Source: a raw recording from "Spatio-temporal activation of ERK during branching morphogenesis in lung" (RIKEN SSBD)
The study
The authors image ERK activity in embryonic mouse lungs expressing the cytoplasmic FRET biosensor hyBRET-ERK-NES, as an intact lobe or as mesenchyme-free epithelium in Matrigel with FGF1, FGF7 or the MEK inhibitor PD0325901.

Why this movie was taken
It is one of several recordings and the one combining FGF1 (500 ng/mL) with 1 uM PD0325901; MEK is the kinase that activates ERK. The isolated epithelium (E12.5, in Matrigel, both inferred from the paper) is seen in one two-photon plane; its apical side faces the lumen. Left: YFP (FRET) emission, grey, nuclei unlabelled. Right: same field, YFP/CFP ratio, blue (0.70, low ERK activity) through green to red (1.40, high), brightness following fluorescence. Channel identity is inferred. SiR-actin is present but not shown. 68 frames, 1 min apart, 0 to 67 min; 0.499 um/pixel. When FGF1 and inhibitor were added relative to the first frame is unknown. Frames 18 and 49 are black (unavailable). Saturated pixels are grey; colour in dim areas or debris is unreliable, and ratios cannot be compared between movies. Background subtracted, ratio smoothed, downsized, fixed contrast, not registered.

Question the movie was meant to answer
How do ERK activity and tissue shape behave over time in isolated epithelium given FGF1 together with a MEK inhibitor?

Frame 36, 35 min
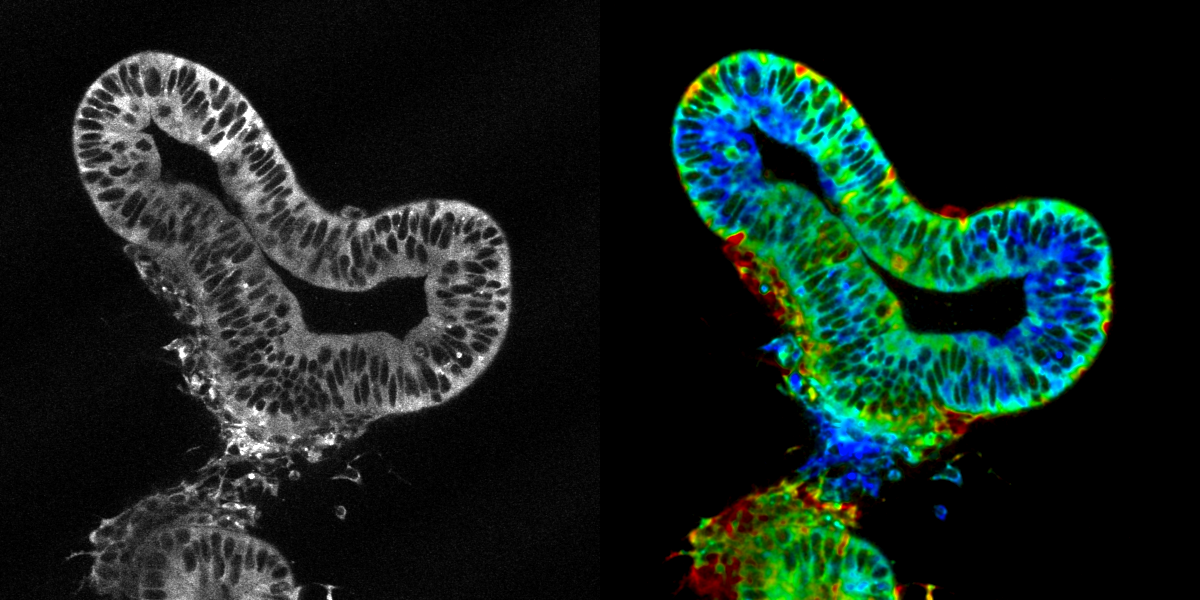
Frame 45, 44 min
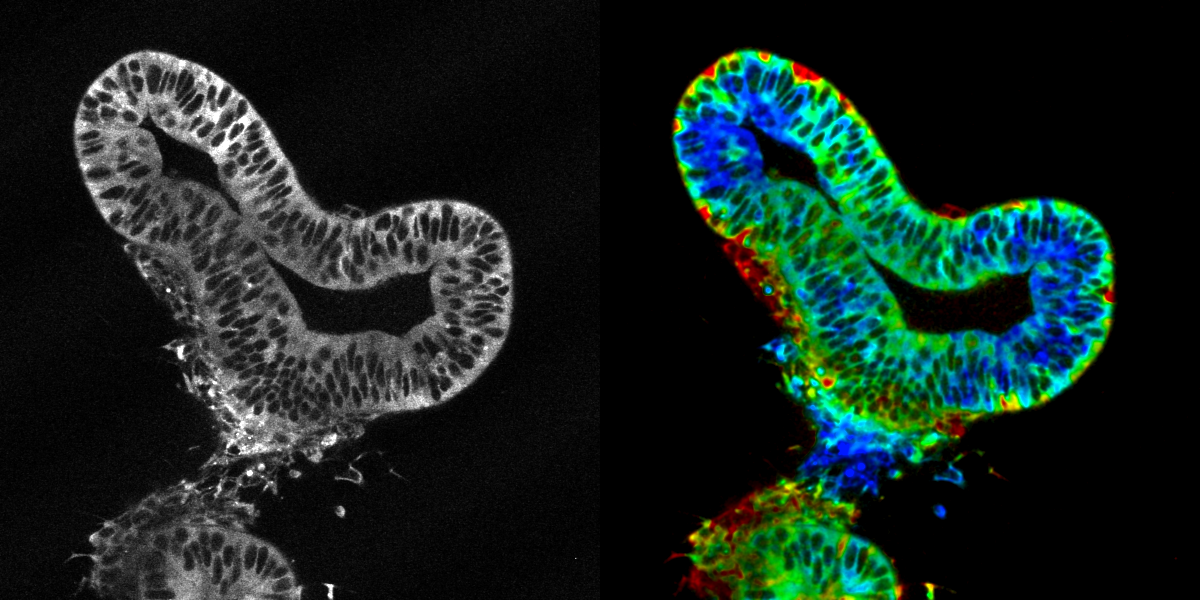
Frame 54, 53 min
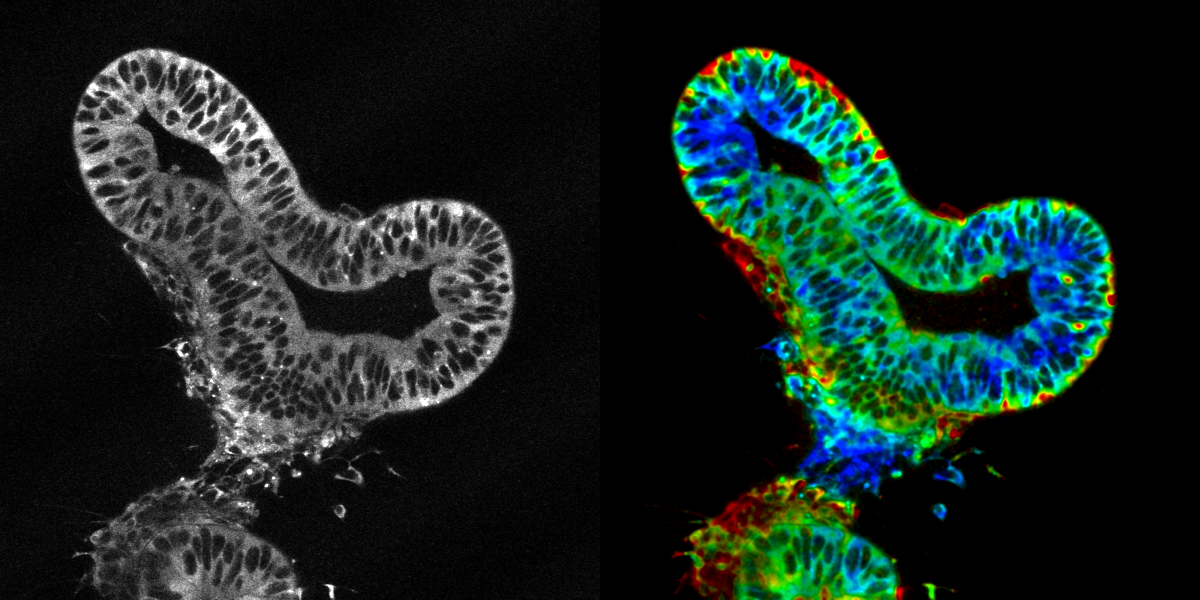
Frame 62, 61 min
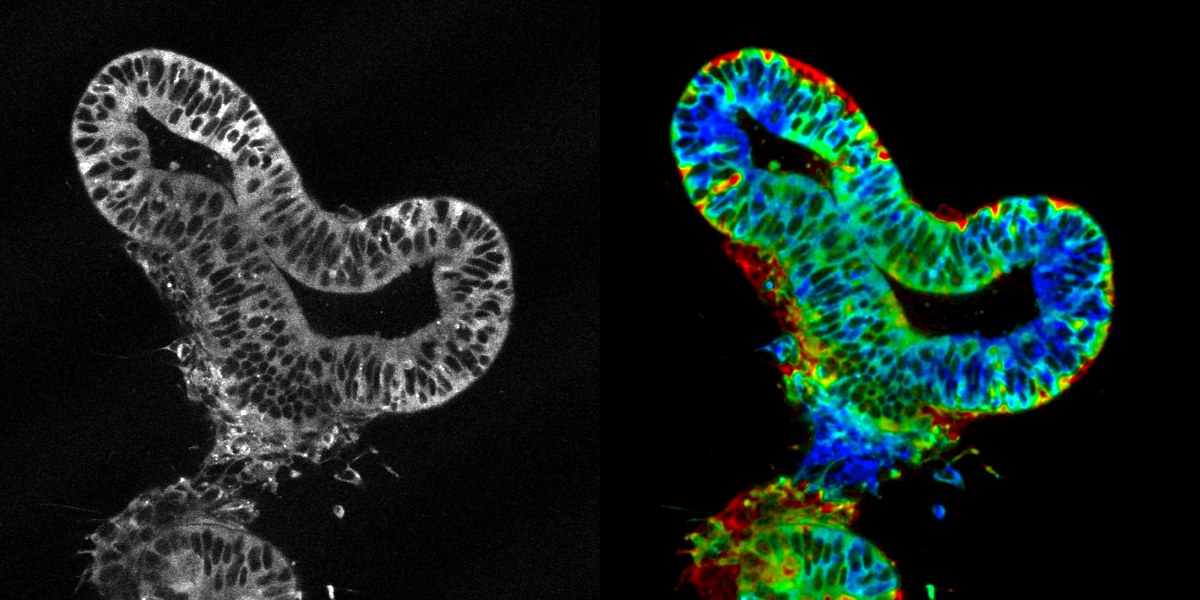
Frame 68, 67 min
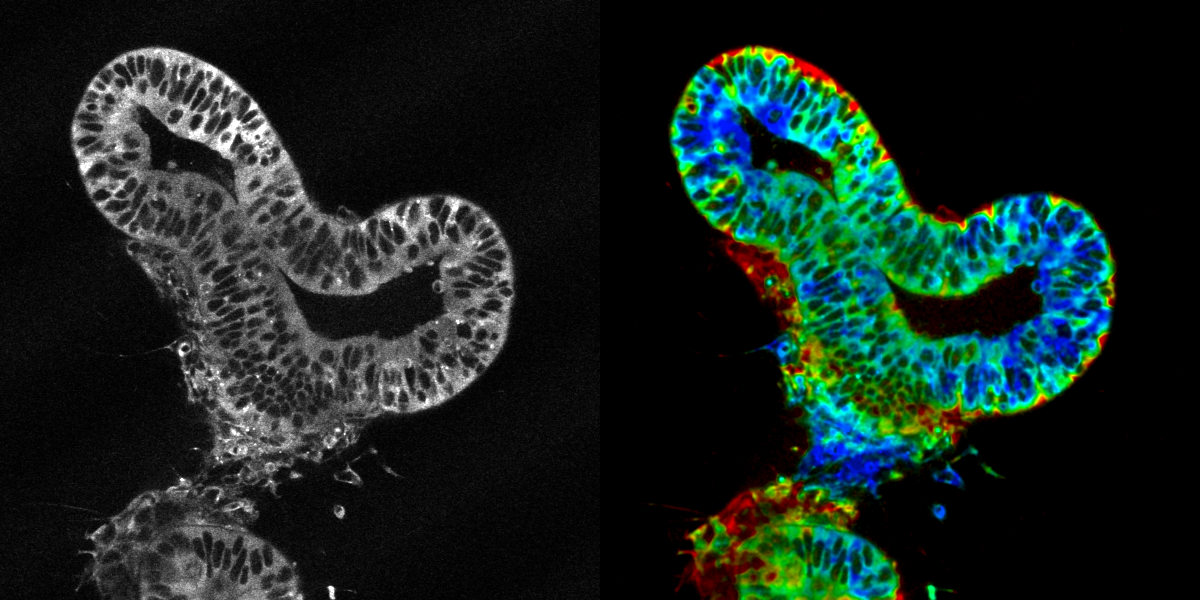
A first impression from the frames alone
Basal rim gains a high sensor ratio despite MEK inhibitor while the adjacent cytoplasm stays low. Seen: high-ratio basal spots appear from about 30 min and grow until roughly the last ten minutes, while lumen-facing cytoplasm at both ends stays lowest and the typical wall ratio drifts slightly down (earlier notes: 13% of the rim at 34 min, about 40% from 56 min). Established: PD0325901 should keep ERK low, and cytoplasmic diffusion should even out a steady gradient within a short cell. Inference: the rim could be basal FGFR signalling escaping the block, another kinase acting on the sensor, a basal pH or protein-state change affecting YFP, stress at the Matrigel face, or a background error specific to the outside. Notes report a similar rim over a low interior in a non-responding FGF1-only tip, so the inhibitor need not cause it.

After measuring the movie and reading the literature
Cell bases gain high ERK-sensor signal in patches
In one embryonic mouse lung tissue given a growth factor plus a drug meant to block ERK, a dozen small patches at the outer (basal) ends of the cells slowly gained a high ERK-sensor ratio while deeper cytoplasm stayed low, and similar patches formed in one non-responding tip without the drug; whether this is ERK activity is untested.

What cannot be said comes first. Nothing here shows that the inhibitor was working, there is no phosphorylation-dead sensor, and one plane cannot separate epithelial end-feet from thin cells lying on them. The cause is therefore untested.

What is seen is clear. In one tissue under FGF1 plus the MEK inhibitor, the middle of the wall stays at about 0.82-0.9, while patches on the basal face gain a high ratio. Twelve segments qualify at 54-62 min, ten first crossing 1.25 at 41-55 min; deep cytoplasm below all twelve ends at or under 0.95. They cover about 2% of the free basal arc at 32 min and 30-32% at 56-64 min, then level off or shrink. It is not a continuous rim, and it builds on a weak basal-high gradient present at frame 1. Patches dip between nuclei like end-feet, and many have edges a few micrometres wide.

A background error at the edge is unlikely: the brightest rim pixels are most often high, and interior pixels of equal brightness almost never are. Smoothing could widen patches but not create the timed rise. CFP, estimated from display brightness, fell 23% in patches against 2% elsewhere, but five of twelve patches are partly saturated. In the seven clean ones CFP fell in all, while YFP fell 13-38% in three. So a clean donor-acceptor exchange is not shown, and local movement in depth is not excluded.

In the FGF1-only movie, one of three tips does not respond through its wall, yet its basal rim goes from 0% to 40% high while its mid-wall stays at 0.95. In that one tip the inhibitor is not needed. SiR-actin was higher inside patches in 25 of 28 patch-frames, repeated views of about five patches, and at matched sensor brightness. Against this, the ratio-actin correlation already exceeded its null in three of three earlier frames, and failed in four of fifteen later ones.

I lean, at about 50%, to a local basal change that is mainly not MEK-dependent ERK, because the patches need no particular drug condition and dim remnant tissue also rises. Escaping local ERK (about 25%) remains open. A flat actin-bright cap on the FGF1 tip shows that spreading cells can look similar. A zebrafish ERK sensor reports probable CDK1 signal under MEK inhibition, so ratio alone is not proof of ERK.

The nearest opened paper images ERK in the same kind of tissue (PMC11364422) at tissue level; basal patches were not found there. The source paper could not be read. A dead sensor, pERK staining and a membrane-labelled z-stack would decide.

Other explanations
Probabilities are for the main cause; rival 2 concerns which cells are involved and overlaps with the others.

1. Local basal FGFR-ERK activity escaping or unaffected by the inhibitor (about 25%). For: end-feet face the ligand; membrane ERK can differ from cytoplasmic ERK; drug action unverified. Against: the same dose is used before/after in mouse cochlea ERK FRET imaging (caption only; result not viewed); a MEK inhibitor speeds decay of the plasma-membrane signal; a diffusible sensor should smooth a 6-8 um gradient unless feet are necked off or separate cells (inference).

2. Separate flat cells spreading between epithelium and Matrigel (about 35%, overlapping). For: remnants have high ratio; many sharp edges; a flat actin-bright high-ratio cap sits on the FGF1 tip at 118-134 min. Against: many patches are triangular feet between nuclei, with no visible flat nuclei or borders. One plane cannot decide.

3. Background or edge error (under 10%). Against: brightest pixels most affected, equal-brightness interior spared. Unresolved: dim lumen turns reddish late.

4. Bleaching, drift or focus as sole cause (about 10%). Against: non-patch rim at the same depth keeps its CFP (-2%). For: slow axial movement could bring a basal cap into the single plane; in 3 of 7 clean patches both channels fall.

5. SiR bleed-through (under 5%). Against: brightest-SiR apical cytoplasm stays near 1.0-1.08 in most frames; it was 1.15-1.21 at 66-78 min.

6. Mitotic CDK1 acting on the sensor: reported as likely for a zebrafish ERK sensor under MEK inhibitor. May explain isolated round high cells, not basal strips.

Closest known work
Nearest: PMC11364422 (opened, passages): ERK FRET in mesenchyme-free E12.5-14.5 mouse lung epithelium with FGF10; curvature-dependent ERK across tissue. Left as new: sub-cellular basal patches, their delayed growth, and their presence with a MEK inhibitor; none in the passages read.
- PMC7289600 (opened, passages): plasma-membrane ERK sustained, cytoplasmic transient, after EGF; linked to protrusion. Differs: membrane-targeted sensor, cell lines, MEK inhibitor sped its decline.
- PMC6337290 (opened, passages): zebrafish ERK sensor; M-phase signals survive a MEK inhibitor, probably CDK1. Same kind of inhibitor-resistant sensor signal; different place and time course.
- PMC7935486 (opened, passages): ERK FRET in mouse cochlear epithelium before/after 1 uM PD0325901; basal protrusions only discussed.
- PMC6156511 (opened, passages): pERK higher at lung bud tips and in cultured endoderm; tissue level.
- PMC12706509 (opened, passages): ERK sensors in HeLa fall at once with 10 uM PD0325901; no basal region.
- PMC6387119 (opened, passages): review of ERK imaging in migrating cells; nothing on this.
- PMC5997707 (not opened; abstract): hyBRET sensors keep the properties of their FRET prototypes.

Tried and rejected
- Dim-edge artefact: rejected by brightness-matched pixels.
- CFP falling to background (the refutation test): estimated CFP stays about 100 pooled, against 20-25 outside; estimated, not raw.
- "CFP-selective in every patch": NOT kept. 5 of 12 patches are display-saturated; in 3 of the 7 clean ones YFP falls 13-38% too, and one patch overall shows no CFP fall.
- "Actin link specific to patches": NOT kept; 3 of 3 pre-patch frames already exceed the null.
- General bleaching as sole cause: rejected by non-patch rim; a local focus change is not excluded.
- SiR bleed-through: unlikely.
- Could processing make it? Smoothing the ratio can widen patches and blunt edges but not create a timed rise from low pixels; constant background subtraction was tested by brightness matching; display clipping at 1.40 and saturation distort size of change, not its presence; the single unregistered plane remains the main limit.
- Not runnable: inhibitor effectiveness, patch-free control, SiR in the inhibitor movie. Source paper not found; a last search was refused at the limit.

